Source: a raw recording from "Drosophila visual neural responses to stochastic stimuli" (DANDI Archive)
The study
The authors image neurons of the motion-detection circuit in the optic lobe of living fruit flies during visual stimulation, and alter ion channel expression in single cell types to ask how the timing of inputs to the direction-selective T4 and T5 cells relates to speed tuning.

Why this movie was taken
It is one of many recordings, from a female control fly with no manipulation listed (Tm3_GC6f), for comparison with flies in which another cell type is altered. Tm3 neurons, excitatory medulla inputs to T4, express GCaMP6f (brighter when calcium rises). One two-photon fluorescence panel (930 nm), grey scale, fixed contrast, lightly smoothed, enlarged 2x. The clip is an excerpt (raw frames 633-1412 of 10105), 4 raw frames averaged per movie frame, about 0.31 s apart, 0 to 59.69 s, assuming 13 Hz (the series header says 3 Hz, taken to be an error). Brief events may be blurred by averaging. The session used visual stimuli, but what was shown during this clip and when is not stored. Horizontal stripes or uniform flicker are probably stray stimulus light. Stored frames appear already motion-corrected, which can leave black margins and jumps; bleaching is uncorrected. Scale not recorded; the picture may be rotated or mirrored.

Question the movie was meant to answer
Does calcium in Tm3 neurons of a control fly change over time during a visual-stimulus session, and if so where and how fast?

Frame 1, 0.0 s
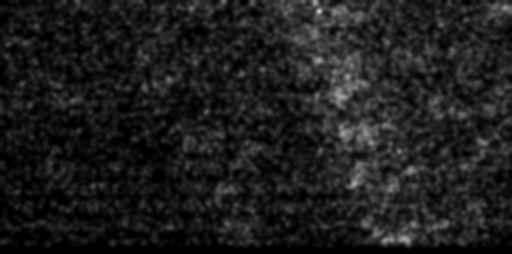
Tm3 neurons carry brightness-increment (ON) signals inward through the fly's medulla, the columnar neuropil behind the lamina. From other work, the lamina cell L1 drives them when light increases. Their arbors span several medulla layers, and in layer M10 they release acetylcholine onto T4 dendrites before the axon continues to the lobula. T4 compares fast excitatory inputs from Tm3 and Mi1 with other inputs offset in space and time, so the speed of Tm3's response helps shape T4's speed tuning. Calcium entering with depolarization brightens GCaMP6f, which lags the voltage, so this movie can follow Tm3 activity but not its fastest timing.

At this moment Tm3 calcium signal is low and patchy. The strongest signal forms a band of separate clumps running the length of the field, with weaker, broken rows on either side. Clumps strung along a band fit arbors or terminals of neighbouring columns lying in one layer, with the flanking rows probably other Tm3 layers or the lobula, though I cannot assign them. Brightness here combines resting calcium, indicator amount and how many processes lie in the plane, so a single noisy frame cannot say whether these columns are active or at rest. This control fly's changes over time must settle that.

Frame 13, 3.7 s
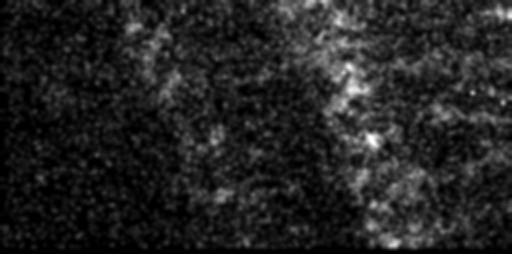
Tm3 calcium begins to rise near 2.8 s, after about 2.5 s of low signal. Within one frame a compact swelling in the main band doubles its signal, the band as a whole gains about 40%, and the row across the dark gap gains about half. All dip again at 3.4 s, then climb higher at 3.7 s, so the rise comes in two steps rather than one smooth climb. Stray stimulus light changes at about the same moment: fine stripes over empty tissue fade and the level there starts to jump between frames. The display probably switched then from a steady to a changing picture. At 3.7 s the arbors gain while empty tissue is darker than before, so leaked light is not what brightens them.

The likely sequence starts with relief from inhibition. In other work L1 hyperpolarizes to light, and less glutamate acting through GluClα, with a GABA pathway, lets Tm3 depolarize (PMC6845231). Calcium then enters through voltage-gated channels and acetylcholine release onto T4 would rise. Clumps brighten unequally, as expected if columns see different parts of the stimulus, though indicator level also varies.

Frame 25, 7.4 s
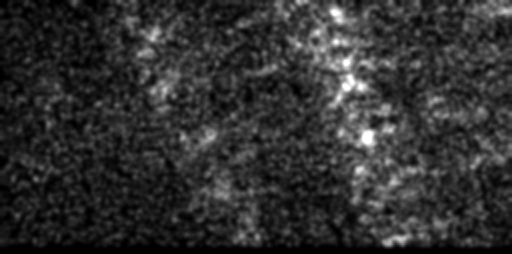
Tm3 calcium stays raised through this interval. With stray light subtracted, the main band runs at about 1.6 times its level in the first 2.3 s and the row across the dark gap at about 2.5 times, and neither returns to the starting level. In other work Tm3 answers a single light step transiently (PMC6845231), so a plateau this long probably means repeated excitation by a changing picture. The jumping stray light over empty tissue fits that.

Smaller wobbles ride on the plateau. The band is weakest from 5.5 to 5.8 s, when a slight sideways brain shift softens it, and strongest at 7.4 s, when stray light is also high. Movement, photon noise and real calcium changes cannot be separated in these wobbles, and no wave passes along the band.

One compact swelling in the band stays bright throughout while arbors beside it fluctuate. It is probably a thick varicosity or terminal, and it holds about twice the signal it had before the rise, so its brightness is a response and not just much indicator.

Thin processes running between the rows, clearest from 4.3 to 5.5 s, are probably Tm3 axons or neurites linking arbors in different layers.

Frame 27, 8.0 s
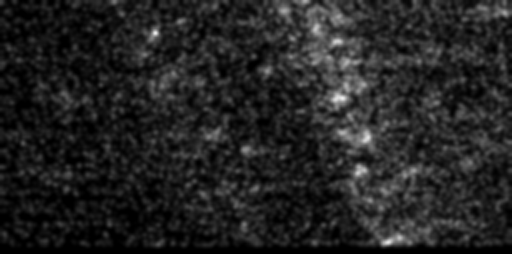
Tm3 calcium starts to fall at the end of this interval. The main band is still bright at 7.7 s and by 8.0 s has lost about half of what it gained at the rise, as has the row across the dark gap. The compact swelling also loses about half of its gain. Fine stripes over empty tissue return at 7.7 s, so the changing picture probably ended just before, L1 again inhibits Tm3, calcium is cleared and acetylcholine release onto T4 would ease.

The fall is selective, which argues against loss of focus. Arbors that responded strongly fade, while a clump farther along the band and the arbor right beside the swelling keep their brightness. A plane moving out of focus should dim these neighbours too. The swelling seems to spread into a patch because it sinks to the level of this unresponsive neighbour, so the two look like one. A small sideways drift of the brain continues but is too slight to account for the drop. A fall of this size within 0.6 s is within GCaMP6f's reach in small neurites.

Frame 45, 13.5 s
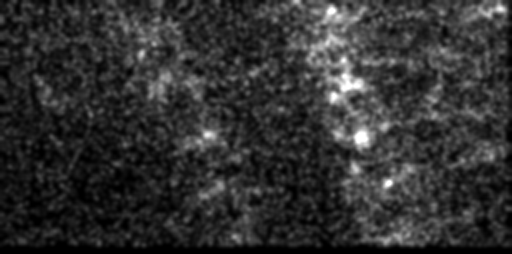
Tm3 arbors undergo a shared calcium rise at the end of this interval, after about 5 s of low signal. The fall in progress at 8.0 s is complete by 8.3 s, and until 13.2 s the main band stays low while the flanking rows nearly fade into noise. One clump in the band stays as bright as it was during the preceding high state and keeps its place, so the arbors are still in focus and the low state is a calcium state.

At 13.5 s, within a single frame, the band gains about half, the row across the dark gap more than doubles and the compact swelling nearly doubles, while the steady clump gains little and the empty tissue brightens only slightly. Excitation reaching many columns at once would do this. Fine stray-light stripes over empty tissue had faded by 12.6 s, about 0.9 s earlier, so a change of display probably came first.

That display change follows the one near 2.8 s by roughly 10 s, which suggests an alternating stimulus acting on Tm3 through L1. Another drop near 18 s with the steady clump in place would support this; irregular returns would favour movement.

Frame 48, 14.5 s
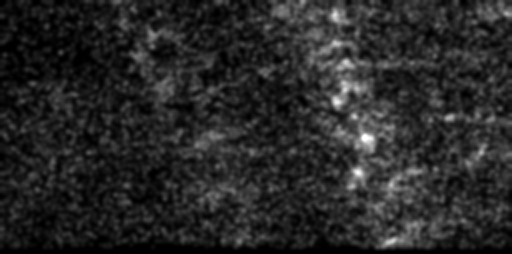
Tm3 calcium stays raised over this second, with wobbles but no return to the low state. With stray light subtracted, the main band eases from its peak at 13.5 s by about a fifth, yet remains well above its level from 8.3 to 13.2 s. The compact varicosity keeps most of its gain and its brightest neighbours hold nearly the same places. The row across the wide dark gap eases more, losing about half of its gain by 14.5 s, when mostly a diffuse streak is visible.

Part of the apparent flicker is stray stimulus light, since empty tissue darkens at 13.8 s and brightens at 14.5 s against the trend of the arbors. Photon noise adds to it, and a slight sideways brain shift begins at 14.5 s. GCaMP6f in thin neurites could partly follow repeated excitation this fast, so flickering visual input to Tm3 remains possible, but single-frame wobbles of this size cannot show it. The compact spot beside the band at 13.5 s and the oblique process at 14.2 s are too close to noise to read as a change of plane.

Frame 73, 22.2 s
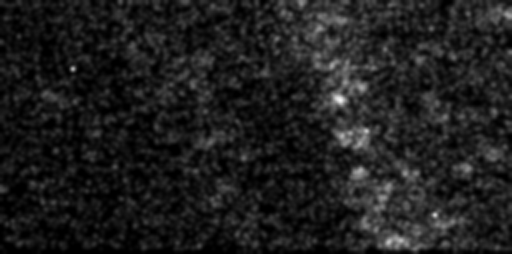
Tm3 arbors stay bright until 17.5 s, then lose about three quarters of their gain by 17.8 s, reach the low state by 18.5 s and stay there to 22.2 s. The drop I predicted near 18 s therefore came, and with the earlier fall near 8 s it fits a slow alternation of roughly 10 s. Fine stray-light stripes return over empty tissue at 17.5 s, so the display probably changed again: L1 resumes inhibiting Tm3, calcium is pumped out and acetylcholine release onto T4 eases.

The fall is selective. The compact varicosity, brightest near 17.2 s, drops by half and merges with the unresponsive arbor beside it into a diffuse patch, ring-like at 18.5 s. The clump next to it in the band stays bright and in place, and the row across the dark gap fades almost into noise. Neither bleaching nor defocus would spare one clump so completely.

Movement does occur: a brief sideways excursion at 14.8 to 15.1 s dims and reshapes the varicosity, which recovers by 15.4 s. No comparable shift accompanies the fall at 17.8 s.

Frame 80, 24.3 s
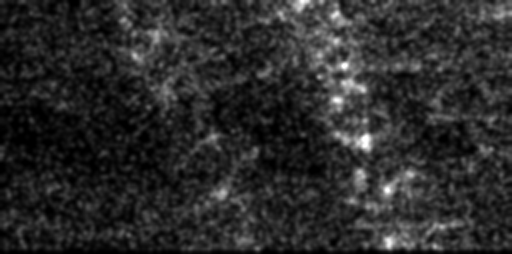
Tm3 calcium climbs again from 22.8 s and reaches its bright state by 24.0 s, about 20 s after the first rise near 2.8 s. This third rise strengthens the idea of a slow alternating stimulus acting on Tm3, probably through L1, with calcium entry and acetylcholine release onto T4 rising again. Fine stray-light stripes over empty tissue fade at 22.8 s, the same frame in which the arbors first gain, so the display and the cells change together.

The return is stepwise and uneven. The varicosity nearly doubles within 0.6 s, by 23.1 s, while the clump next to it, already bright, gains little. More band arbors stand out by 23.7 s, and the row across the dark gap, which begins to rise at 22.8 s, shows clearer clumps and fine branches by 24.0 to 24.3 s. Unequal and staggered gains are expected if columns see different parts of the picture.

Calcium entering thin neurites lifts them out of the noise. The varicosity turns from a patch into a compact spot because it outshines the weakly responding arbor beside it. Bleaching cannot explain the earlier drop, since the signal recovers.

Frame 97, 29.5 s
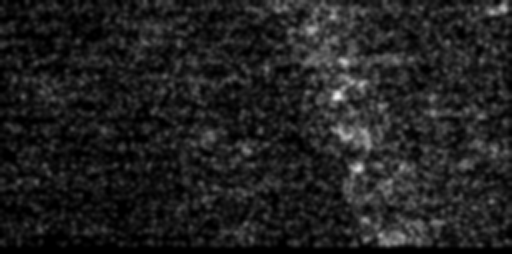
Tm3 arbors hold their brighter state until 27.7 s, then lose signal over about 1.2 s and are low from 28.9 to 29.5 s. This third drop, about 10 s after the one near 17.8 s, strengthens the slow cycle. Fine stray-light stripes return over empty tissue at 27.7 s, just as the fall begins, so the changing picture probably ended: L1 inhibition resumes, calcium is cleared and acetylcholine release onto T4 eases.

Within the bright phase the arbors are not steady. Most band clumps dim from 26.2 to 26.5 s and recover by 27.1 s, so faster calcium changes, noise or slight movement ride on the slow cycle. Thin processes bridging the dark gap, probably Tm3 neurites, are visible until about 27 s and sink into noise in the low state.

The drop repeats the earlier pattern: the varicosity fades toward the level of the arbor beside it and the two read as one patch, while the clump next to them stays bright in place and the row across the gap nearly vanishes. The same arbors are spared each time, which fits differences in response between Tm3 neurites better than a moving plane.

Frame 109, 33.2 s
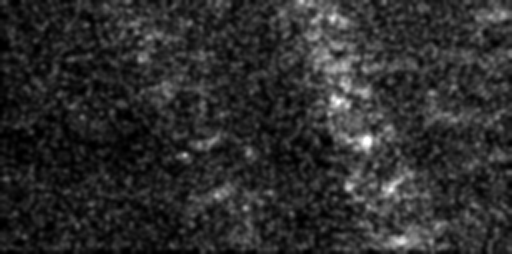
Tm3 calcium rises between 32.6 and 33.2 s, after staying low since 28.9 s. This fourth rise comes about 10 s after the last, so a regular cycle is well supported. Fine stray-light stripes over empty tissue fade at 32.6 s, just before, as at the earlier rises. A display that alternates between a steady and a changing picture is therefore the likeliest cause, acting on Tm3 through L1, with calcium entry and acetylcholine release onto T4 climbing together.

The step takes about 0.6 s, well within GCaMP6f's reach. Band arbors brighten together and oblique neurites reappear across the dark gap. The varicosity, part of a curved patch with the unresponsive arbor beside it, becomes a compact spot at one end of that patch as it alone brightens.

Small movement is present too. The brain shifts slightly sideways from 31.7 to 32.6 s, and at 32.6 s the band, the varicosity and the neighbouring clump all weaken together before recovering. A loss shared by responsive and unresponsive arbors is what slight defocus should look like, and it differs from the selective falls of the slow cycle.

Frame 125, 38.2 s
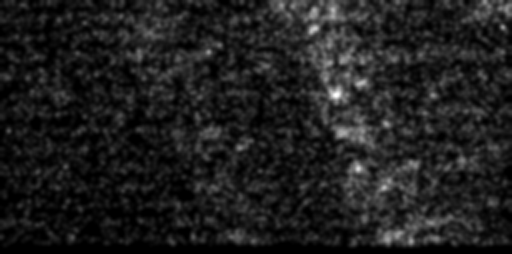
Tm3 arbors stay in their brighter state for about 4.5 s, then lose signal between 37.5 and 38.2 s. This fourth drop comes about 10 s after the last, so both rises and falls now recur regularly. Fine stray-light stripes are back over empty tissue by 37.5 to 37.8 s, as at the earlier falls, so a slow visual stimulus is the likeliest driver: L1 inhibition would return, Tm3 would clear calcium, and acetylcholine release onto T4 would ease.

During the bright phase the varicosity looks paired and lobed at 34.8 s and is compact again by 36.6 s. At 34.8 s the varicosity weakens while the arbor beside it keeps its brightness, so the two appear as equal lobes; the whole band is low in that frame and recovers by 35.1 s. A brief calcium dip, noise or slight movement could each do this. Thin neurites beside the band and across the dark gap are clearest near 36.3 to 36.6 s, when the signal peaks.

At 38.2 s the varicosity is again a weak patch, the neighbouring clump stays bright, and the row across the gap has mostly faded. No lasting shift accompanies the fall, and the spared clump speaks against defocus.

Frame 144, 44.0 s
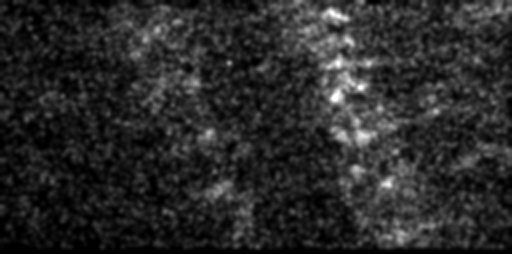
Tm3 arbors return to their brighter state more gradually than before, from about 41.8 s to 44.0 s. This fifth rise keeps the 10 s rhythm. Fine stray-light stripes fade near 43 s, so a display change acting on Tm3 through L1 remains the best explanation for the main gain, with calcium entry and acetylcholine release onto T4 increasing.

The recovery is staggered. The band creeps up from 41.8 s and the clump next to the varicosity brightens first, before the stray light changes. The varicosity strengthens at 42.5 s and is bright and compact by 43.1 to 43.4 s, while the row across the dark gap stays near its low level until 43.1 s and jumps with the other band arbors at 44.0 s. The display switch does not explain the early part, which could be spontaneous activity or slight movement. Columns viewing different parts of a picture could respond in the later order, but no clear wave travels along the band. The varicosity is weaker at 44.0 s than at 43.4 s while others brighten.

In the low state the neighbouring clump flickers from frame to frame, with weak frames at 39.1, 40.0 and 41.2 s and bright ones between, rather than fading steadily. A sideways brain shift accompanies the first of these.

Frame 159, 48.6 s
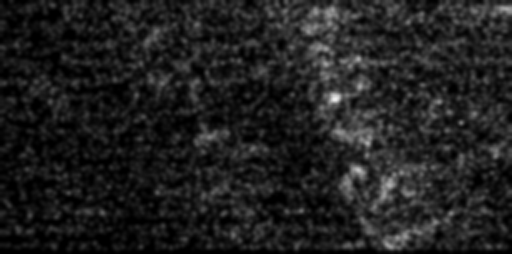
Tm3 arbors hold their brighter state until 47.4 s, then lose signal in steps to 48.6 s, roughly 10 s after the last drop. This fifth fall keeps the rhythm. Fine stray-light striping, absent since about 43 s, returns at 48.0 s and is still present at 48.6 s, so the display probably changed as the arbors fell: L1 inhibition resumes, calcium is cleared and acetylcholine release onto T4 eases.

The varicosity is compact at 44.9 s, elongated by 47.1 s and already weak at 48.0 s, when the neighbouring pair of clumps is still bright. One of that pair then fades to half by 48.6 s while the other weakens only slightly and stays put. The thin neurite crossing the dark gap, clear from 46.2 to 48.0 s, is lost with the row beyond it.

Staggered dimming, spread over about 0.6 s, could reflect columns losing excitation at different times. At 48.6 s curved arbors and an oblique process farther along the band stand out; a spot among them has the same signal as before, so they look prominent because their responsive neighbours have faded, not because a new plane has come into view.

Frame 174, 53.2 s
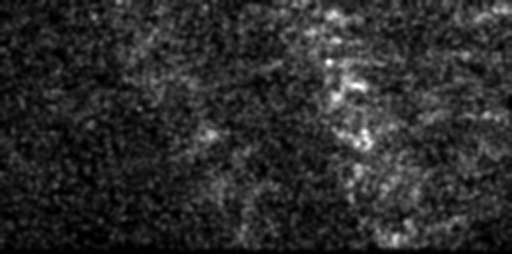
Tm3 arbors stay in their low state to 52.3 s, then return toward the brighter state by 53.2 s, about 10 s after the last rise. This sixth rise keeps the rhythm. Fine stray-light stripes fade between 52.6 and 52.9 s, so a change of display acting on Tm3 through L1 again fits, with calcium entry and acetylcholine release onto T4 climbing within about a second.

The gain is unequal. The fainter member of the pair next to the varicosity nearly doubles, and clumps across the dark gap re-emerge, while the brighter member of that pair ends near the level it held through most of the low state. This clump hardly takes part in the rise, so columns or neurites evidently differ in their input or in how much their calcium can change. The varicosity, now a curved cluster of spots, has regained about half of its usual gain.

The brain moves sideways from 50.5 to 52.0 s, the largest shift so far, and returns by 52.6 s. The varicosity's brief sharp spot at 51.1 s and the brighter clump's swing from strong at 51.7 s to weak at 52.3 s fall within or just after this excursion, so movement or noise probably explains them.

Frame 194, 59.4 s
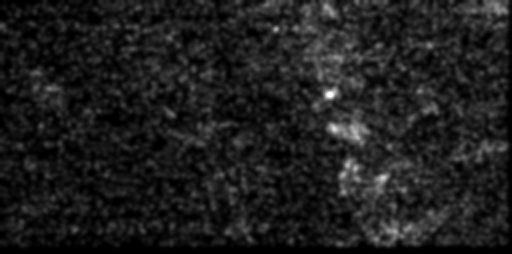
Tm3 arbors keep their brighter state to 57.2 s, with dips at 53.8, 55.4 and 56.3 s, then lose signal by 58.5 s and stay low at 59.4 s, about 10 s after the last drop. This sixth fall completes a regular rhythm, though its period rests on the assumed frame rate. Fine stray-light stripes return between 57.5 and 57.8 s, as at the earlier falls. Probably the changing picture ends, L1 inhibition resumes, Tm3 clears calcium and acetylcholine release onto T4 eases.

The varicosity, weak at 55.4 s, is brightest and compact at 56.9 to 57.2 s, then sinks toward the arbor beside it and reads as a patch again. In the pair next to it, one clump fades while the other stays bright to 59.1 s, and the row across the gap nearly vanishes. That selectivity recurs at every fall. The persistent clump may hold high resting calcium or much indicator, or belong to a column the stimulus drives little.

Movement joins in here: the brain drifts sideways from 57.8 s and remains displaced at 59.4 s, when the band is slightly below earlier low states. The last part of this fall is therefore less certain as calcium than the first. Recorded stimulus times or a calcium-insensitive marker would settle it.

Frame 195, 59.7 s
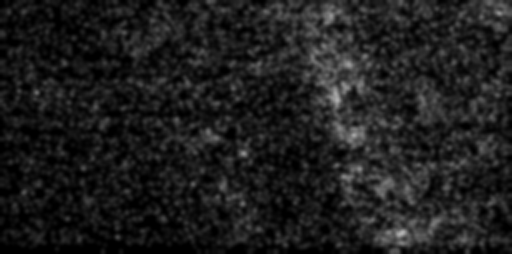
Tm3 arbors remain in their low state as the clip ends, and the change over these last 0.3 s is probably brain movement rather than a new calcium event. The sharpest spot in the main band at 59.4 s becomes a weak, elongated streak, and the clumps farther along soften together, while the signal of the band as a whole hardly changes. GCaMP6f can decay this quickly, but clearing calcium should dim arbors without reshaping them. The sideways displacement grows and the pattern matches the usual one less well than at any other time, so the plane has probably moved as well.

Over the minute, Tm3 signal in this control fly rose and fell about every 10 s along the band and in the row across the gap, with transitions of 0.3 to 2 s. Stray light over empty tissue changed character at each transition, and the same unresponsive clumps stayed bright through the low states. Calcium driven by an alternating visual stimulus, acting through L1, is therefore the likely cause, with movement adding brief disturbances. Transmitter release onto T4 was inferred throughout, never seen.

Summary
Tm3 neurons carry light-increment signals through the medulla. From other work, light hyperpolarizes their main input L1 and so relieves Tm3 of glutamatergic inhibition, with a GABA pathway contributing (PMC6845231). Tm3 releases acetylcholine onto T4, where its timing helps shape speed tuning. GCaMP6f reports calcium, not voltage or release.

Tm3 arbors in this control fly alternated between two calcium states. The brighter state began at 2.8-3.7, 13.5, 22.8-24.0, 32.6-33.2, 41.8-44.0 and 52.6-53.2 s. It ended at 7.7-8.3, 17.5-18.5, 27.7-28.9, 37.5-38.2, 47.4-48.6 and 57.2-58.5 s. In each cycle of about 10 s the arbors stayed bright for roughly 4-5 s. With stray light subtracted, the main band rose to about 1.4 times its low level and the row across the dark gap to about twice, with no clear wave. The display probably alternated too: stray light over empty tissue showed fine steady stripes in the low states and jumped between frames in the bright ones, switching within about a second of most calcium changes. Repeated recovery rules out bleaching as the cause. Brain movement was real but brief, clearest near 15, 51-52 and 58-59.7 s.

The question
Yes. Tm3 calcium very probably changes over time: a 10 s rhythm with transitions of 0.3-2 s, in the responsive clumps of the main band and, proportionally most, in the row across the gap. The low frames at 0.0, 29.5 and 59.7 s against the brighter ones at 13.5 and 44.0 s show this. Several clumps in the same plane change by only about a tenth while the varicosity gains about three quarters, and the steady clumps are no blurrier in the low state, so defocus is a poor explanation. The varicosity becomes a patch when it sinks to the level of the unresponsive arbor beside it. Four other control flies show a period of about 10 s, which points to a shared stimulus schedule. Averaging and GCaMP6f kinetics hide faster Tm3 timing, and the period depends on the assumed 13 Hz. What was shown remains unknown, so the movie cannot show visual tuning or an effect on T4.

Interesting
First, Tm3 arbors hold a plateau for 4-5 s without declining. In other work Tm3 responds transiently to a 5 s flash (PMC6845231), so the plateau probably means repeated excitation by a changing picture, which the jumping stray light also suggests. Confidence is moderate. Aligning the trace to stimulus times, and comparing a steady light step with a flickering one in the same fly, would test it.

Second, some arbors hardly respond, although they lie beside ones that nearly double. They could hold high resting calcium, contain more indicator, or belong to columns or layers the stimulus drives little. I am fairly sure they are steady and unsure why. Single-cell labelling and receptive-field mapping would separate these.

Third, separate rows change together, within one movie frame, and the row across the gap changes proportionally more. If these are layers of the same Tm3 cells, calcium rises throughout each neuron and the rows differ in baseline or gain. Confidence is low because the layers are not identified. Tracing single cells and comparing layers at faster frame rates would test it.

